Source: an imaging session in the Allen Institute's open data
# Moving dots drive VIP interneurons in three visual areas, until the mouse's pupil is hidden

Over the course of this session the mouse's eye slowly narrowed. For 37 minutes the VIP interneurons of its primary visual cortex answered a field of moving dots with undiminished strength. Then the pupil disappeared from the camera's view, probably behind the lid or tear fluid, and the response vanished. It came back when the pupil reappeared, and vanished again. Meanwhile the same class of cell in a neighbouring area had become twice as active as before.

That accident is the sharpest example of a pattern that runs through the recording. VIP cells are often treated as a single population that broadcasts arousal, and here they did tend to rise together when the mouse stirred. But their visual behaviour differed from area to area: in sign, in speed, in preferred direction, and in what they did when a stimulus ended.

## The cells and the experiment

VIP cells are inhibitory neurons, named for vasoactive intestinal peptide and concentrated in the upper cortical layers. Other work has shown that they inhibit somatostatin (SST) interneurons, which in turn inhibit both pyramidal cells and the VIP cells themselves. When VIP cells win this contest, pyramidal cells are released from inhibition. High-contrast gratings favour SST cells, whereas faint gratings favour VIP cells (Millman et al., 2020, PMC7591255). Only VIP cells were recorded here, so every statement below about their partners is an inference.

The mouse was a five-month-old male whose VIP cells made the calcium indicator GCaMP6f. It sat head-fixed on a running disc, with no task or reward. Four areas were imaged together, each at two depths between 85 and 191 µm, about 11 times a second. There were 34 cells in primary visual cortex (V1), 29 in the lateromedial area (LM), 31 in the posteromedial area (PM) and 38 in the rostrolateral area (RL). Cells appearing at both depths count once among these 132.

The mouse first saw small flashed gratings that map receptive fields, then 80 high-contrast drifting gratings, then a grey screen and a black one. The main block was 51 minutes of bright dots moving on a dark background, in 2,024 one-second trials separated by half a second. The dots filled a wide field, or only a central patch about an eighth as wide, or both with different directions. All, 60% or none of the dots moved together, a property called coherence.

A response below is the change in fluorescence from 0.3 s after onset to the end of the stimulus, relative to the moment of onset, as a percentage of baseline fluorescence. "Wide-field" trials include those with a differently moving centre. Dot responses come from the first 37 minutes unless stated otherwise.

## Dots excite the cells that gratings suppress

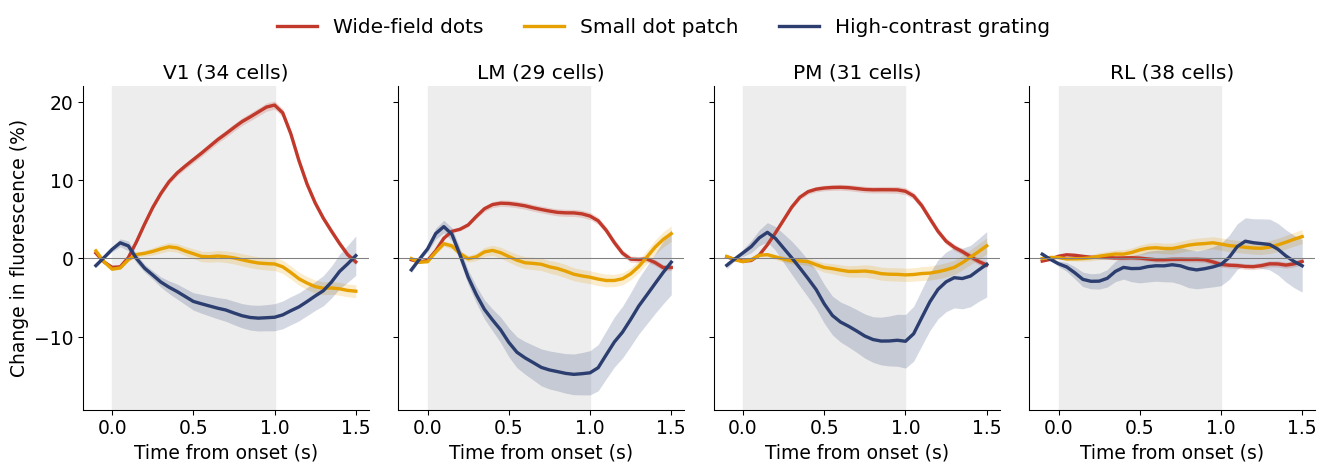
Wide-field dots excited 87 of the 94 VIP cells in V1, LM and PM: 33 of 34 in V1, 24 of 29 in LM and 30 of 31 in PM. The mean responses were 15%, 6% and 9%. Gratings did the reverse, lowering fluorescence by 6%, 12% and 7%. They significantly suppressed 51 of the 94 cells (37 by a stricter test) and excited one. Forty-five cells were both excited by dots and suppressed by gratings.

The excitation did not need the mouse to move: in still trials, V1 cells gave 13%. It also belonged to the cell bodies, whose raw signal rose four to seven times as much as that of the surrounding tissue. The suppression was clearest when there was activity to remove. In the 26 still grating trials V1 was already quiet and fell only 1%, while LM and PM fell 7% and 6%. At a matched, moderate pupil size, V1 cells sat 38% above baseline on the grey screen and 2% below it during gratings.

The dots lifted the cells from a low starting point. At rest, V1 cells sat 1% above baseline at the end of the dark gaps and 14% during wide-field dots, against 8% on the black screen and 22% on the grey. LM and PM reached 11% during dots, less than in the minute or so of rest on either blank screen (15–27%).

RL was the exception. Its mean response to wide-field dots was zero, with 7 cells weakly excited and 15 weakly suppressed. Only 7 of its 38 cells had a mappable receptive field, against 18 in V1, 28 in LM and 25 in PM. This part of RL may simply have faced a region of space that the screen covered poorly.

One guess about the reversal is that scattered dots excite VIP cells without recruiting enough SST cells to silence them, whereas a continuous grating recruits SST cells fully. The dots would then act like a faint grating, although each dot is bright. But the two stimuli came at different times and on different backgrounds. Each wide field also brightened the screen enough to constrict the pupil, and no stationary dots were shown, so light as well as motion may drive the response.

## V1 and PM favour front-to-back motion, but the mouse reacts to the opposite

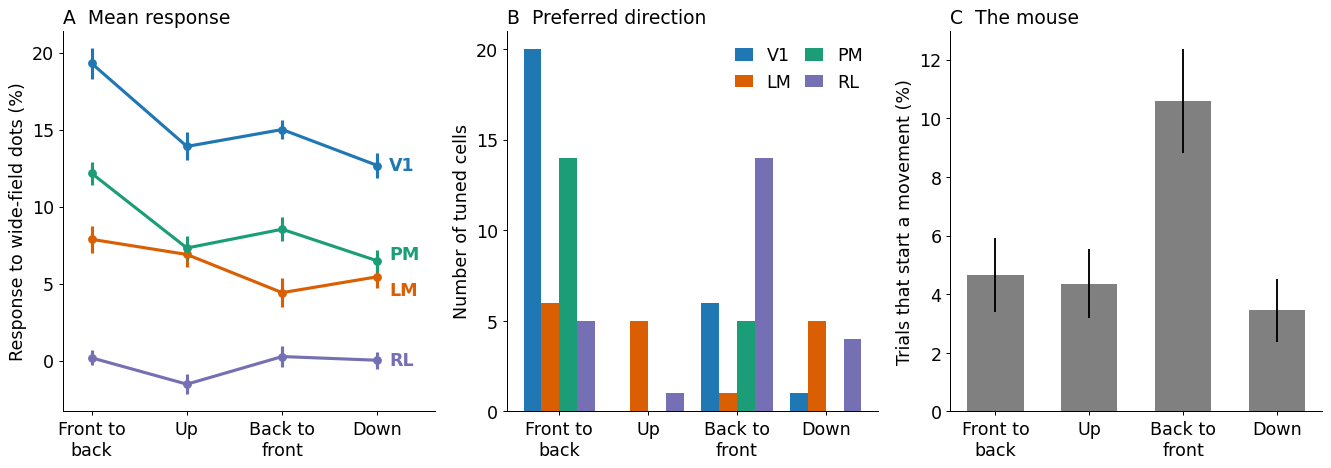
Eighty-seven of the 132 cells distinguished among the four main directions of wide-field motion. In V1 and PM their preferences were lopsided. Of 46 tuned cells, 34 preferred front-to-back motion, 11 preferred back-to-front and only one preferred a vertical direction. Front-to-back is the way the world streams past the eye of a mouse walking forward. (The direction names assume the usual convention for this screen arrangement.) V1 cells gave 19% to that direction and 14% to the others, and PM cells gave 12% and 7%.

LM preferences were more scattered. The LM response doubled, from 3.9% to 8.3%, as coherence rose from 60% to 100%. V1 gained a similar amount from a higher start, 14% to 17%, and PM barely changed. Fully incoherent dots did about as well as 60% coherence, giving 14% in V1 and 5% in LM. In RL, 14 of the 24 tuned cells preferred back-to-front motion.

Direction explained only about 2% of an average cell's trial-to-trial variance, yet preferences were durable. Of 49 cells tuned in the first half of the 37 minutes, 41 kept the same best direction in the second half. Chance predicts a quarter, and each area's shared bias just over half. Together the cells identified the direction on 65% of held-out trials, against 25% by chance.

The mouse had a bias of its own. Over the whole dot block, it began to move from rest on 10.6% of back-to-front trials (32 of 302), against 4.2% for the other three directions (36 of 867; p = 0.0006 across directions). Because movement excites VIP cells, this works against the front-to-back bias. In still trials PM cells gave twice as much to front-to-back motion as to the rest, 10.5% against 5.1%. Discounting wheel, pupil and eye movements left the population 63% correct. RL's preference is more suspect, since it matches the direction that stirred the mouse. It weakened in still trials, and small unmeasured movements could contribute.

Millman and colleagues found a front-to-back bias in V1 VIP cells with faint gratings, and it was weak in stationary mice. This session shows the bias with dots, in a mostly stationary animal, and in PM as well as V1. It may reflect biased excitatory input, since the same study found a slight leaning the same way in upper-layer pyramidal cells.

## LM and PM level off early while V1 cells keep climbing

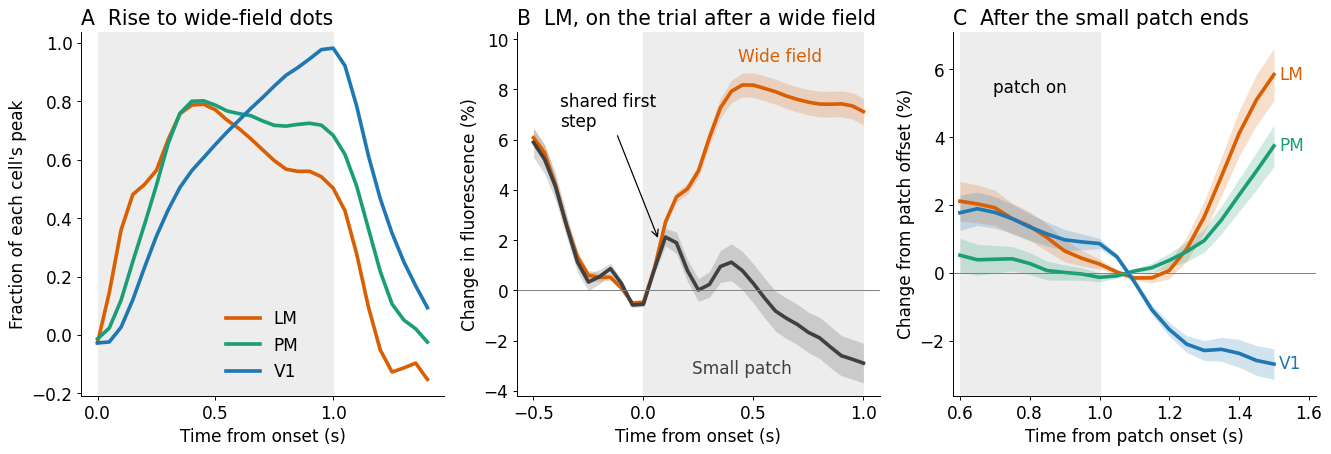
V1 was the last area to reach its peak (panel A). The median excited cell reached half its peak at 0.14 s in LM, 0.26 s in PM and 0.36 s in V1. Nearly all excited V1 cells peaked at 0.8 s or later, compared with about half in PM and a third or fewer in LM. Each cell held its place in this sequence: across the 87 excited cells, rise times in the two halves of the period had a rank correlation of 0.86.

Much of LM's lead came from a quick first step that depended on the previous trial. After a wide field, the step was about 3% whether a wide field or only the small patch came next (panel B). After a patch it was about 1%. It is probably a rebound from the stimulus that had just ended. With patch trials subtracted to cancel this carry-over, half-peak times were 0.24 s in LM, 0.29 s in PM and 0.39 s in V1. That order survived removal of background light and held in still trials, and the two depths in each area agreed.

This does not mean that signals reach LM before V1. Calcium accumulates during steady firing, so a sustained response takes longer to reach half its peak than a brief one. The likely reading is that V1 VIP cells receive continuous drive while the dots are on, whereas the drive to many LM and PM cells wanes after about 0.4 s.

## A small patch does little until it disappears

The central patch alone produced almost no mean response in V1 (0.2%), and little even in the 11 V1 cells whose mapped receptive fields lay within 15° of the screen centre. Most patches, however, arrived in the wake of a wide-field response. When a patch followed another patch, V1 cells gave 9% (62 trials). Fading calcium, and perhaps lingering suppression, therefore hides a real response, though a smaller one than the wide field evokes. With gratings, VIP cells are known to prefer small stimuli (Dipoppa et al., 2018, PMC5946730). No such preference appeared with these dots, although only one patch size was tried and it carried far less light than the wide field.

The population also showed no enhancement when centre and surround disagreed. A centre moving against its surround changed the V1 response by −2.4 percentage points relative to uniform motion, with a 95% margin of ±3.7. LM and PM were similar, but most of their receptive fields were centred away from the patch. Only 7 of the 132 cells registered the direction of a centre embedded in a surround. The population mostly reported the wide field.

In LM and PM the patch's clearest effect came after it ended (panel C above). Starting 0.2 to 0.3 s after it vanished, 20 of 29 LM cells and 19 of 31 PM cells became more active. The area means rose by 5.4% and 3.2% within about half a second. Only 2 of 34 V1 cells and 3 of 38 RL cells did so. The rise was smaller in still trials (2.7% and 2.1%, detectable in about half as many cells), and it occurred whichever stimulus came next. After wide-field dots, mean fluorescence in both areas fell instead.

Release from inhibition, or input signalling a drop in light, could produce this rise. Expectation is another candidate, because VIP cells are known to ramp up when a predictable image is omitted (Garrett et al., 2020, PMC7043888), and a patch trial omits the usual wide field. The delay after offset fits an off response, but the fixed rhythm of the trials leaves the question open.

## The V1 response barely adapts

V1 cells did not tire over seconds. They gave 14.9% to the first wide field after a patch, and 15.4% to the sixth or later in an unbroken run. Repeating the previous direction did not weaken the response either. LM, in contrast, depended strongly on what came before. Already raised after a patch, it gave under 1% to the first wide field and 8% to the sixth or later.

Nor did V1 cells tire over tens of minutes. In still trials, successive thirds of the first 37 minutes gave 13.1%, 13.7% and 12.7%. LM did not decline either, and PM grew from 5.0% to 7.9%. The off response to the patch did fade over the same period, from 7.2% to 4.4% in LM and from 5.4% to 1.9% in PM, though in LM it then climbed to 10% as the eye narrowed further.

Familiar images come to suppress VIP cells after days of training (Garrett et al., 2020). Nearly 1,200 wide-field presentations brought no such reversal here. That change may need days, or a task, or a fixed picture that can be recognised. Since the eye was narrowing throughout, changing input could also have masked some adaptation.

## With the pupil hidden, V1 falls quiet while LM stays active

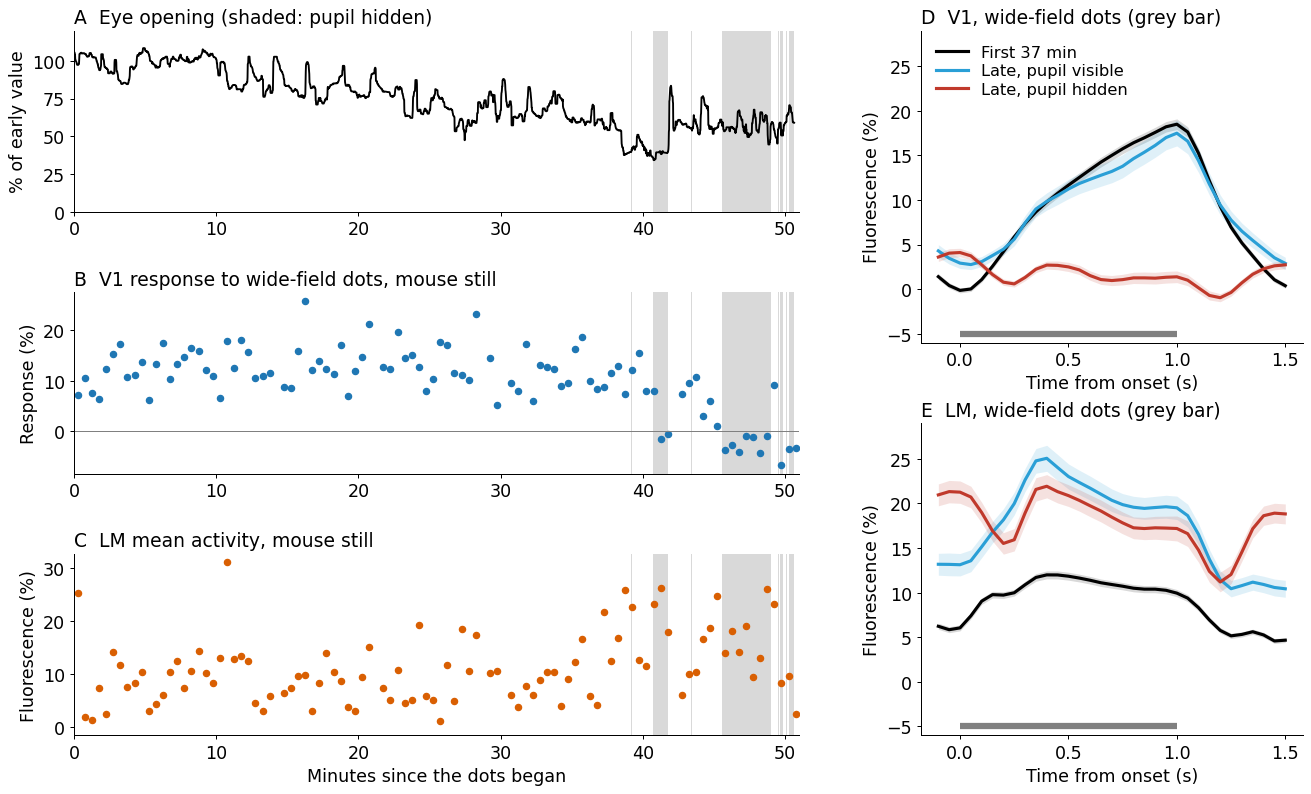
The eye opening shrank to about two-thirds of its early height by minutes 30 to 37, and to about 40% by minute 39. Even then V1 gave an 11% response. In the final 13 minutes the camera lost the pupil on 235 trials, about six minutes in all, mostly in two long episodes. In the second and longer one the measured opening was erratic and near 55%, so tear fluid may have helped to obscure the pupil.

With the mouse still and the pupil hidden, V1's response to wide-field dots fell from 13.2% to −2.1%. PM's fell from 6.5% to −0.5%. On late trials with the pupil visible, the two areas still gave 9.4% and 6.3%. Information about direction followed the same pattern. A readout learned from the first 37 minutes was right on 53% of late trials with the pupil visible, and on 24%, which is chance, with it hidden.

Bleaching or drifting focus would not readily reverse in this way. Ordinary low arousal is also a poor explanation, since earlier still trials with the smallest pupils gave a full 15% in V1. Sleep cannot be excluded, as both long episodes ended with a bout of movement. Most probably, though, the cells had just lost their view of the dots.

LM's overall activity went the other way. With the pupil hidden, its mean fluorescence above baseline doubled from 8.7% to 17.6%, about its resting level on the blank screens, while V1's fell from 7.9% to 1.8%. Activity rose in 23 of 29 LM cells but in only 3 of 34 V1 cells. The cells at 85 µm carried most of the change, going from 8% to 23%, against 9% to 12% at 157 µm. LM too lost its net response to the dots, but it still followed the rhythm of the screen, with a dip and a rebound after both onset and offset (panel E). Some light was evidently getting through.

The rise in LM began about three minutes before the first long episode. It was nearly as large on late trials with a narrowed eye and a visible pupil (16.4%), and it partly subsided when the mouse roused and opened its eye.

One guess is that a sharp image supplies both excitation and inhibition to VIP cells, with excitation dominant in V1 and inhibition stronger in superficial LM. Blurring the image would then silence one group and release the other. Against this, the LM cells most suppressed by gratings were not the ones that gained most. A change of brain state that acts differently on the two areas remains possible.

## Movement lifts all four areas together

The mouse moved for only about a tenth of the session, in short bouts, but those bouts outweighed the dots. Mean fluorescence rose from 8–9% above baseline at rest to 42% in V1, 36% in LM, 57% in PM and 28% in RL. During gratings, however, movement took V1 to only 15% while PM reached 98%. Activity followed pupil size in 107 of the 132 cells and ran opposite to it in 11. This came mostly from the dilations around movement; at rest the link was weak, and in LM more often negative. In RL, 27 of 38 cells followed the pupil, so their weak visual responses are unlikely to reflect unhealthy cells. On trials near a movement, responses to dots were about 1.5 times larger in V1 and twice as large in LM and PM.

At rest the areas largely went their own ways. Trial-to-trial fluctuations had mean correlations of 0.14 to 0.20 between cells of one area, and 0.00 to 0.08 between cells of different areas. Shared background signal could inflate the first figure.

Activation of VIP cells by locomotion is well established and persists in darkness (Pakan et al., 2016, PMC5030095). It probably arrives through widespread neuromodulatory and long-range inputs. In this mouse that common signal sat on top of local visual circuits that treated the same screen quite differently. Each area was sampled at one site in one animal, so those differences could belong to the patch of visual space sampled as much as to the area itself.

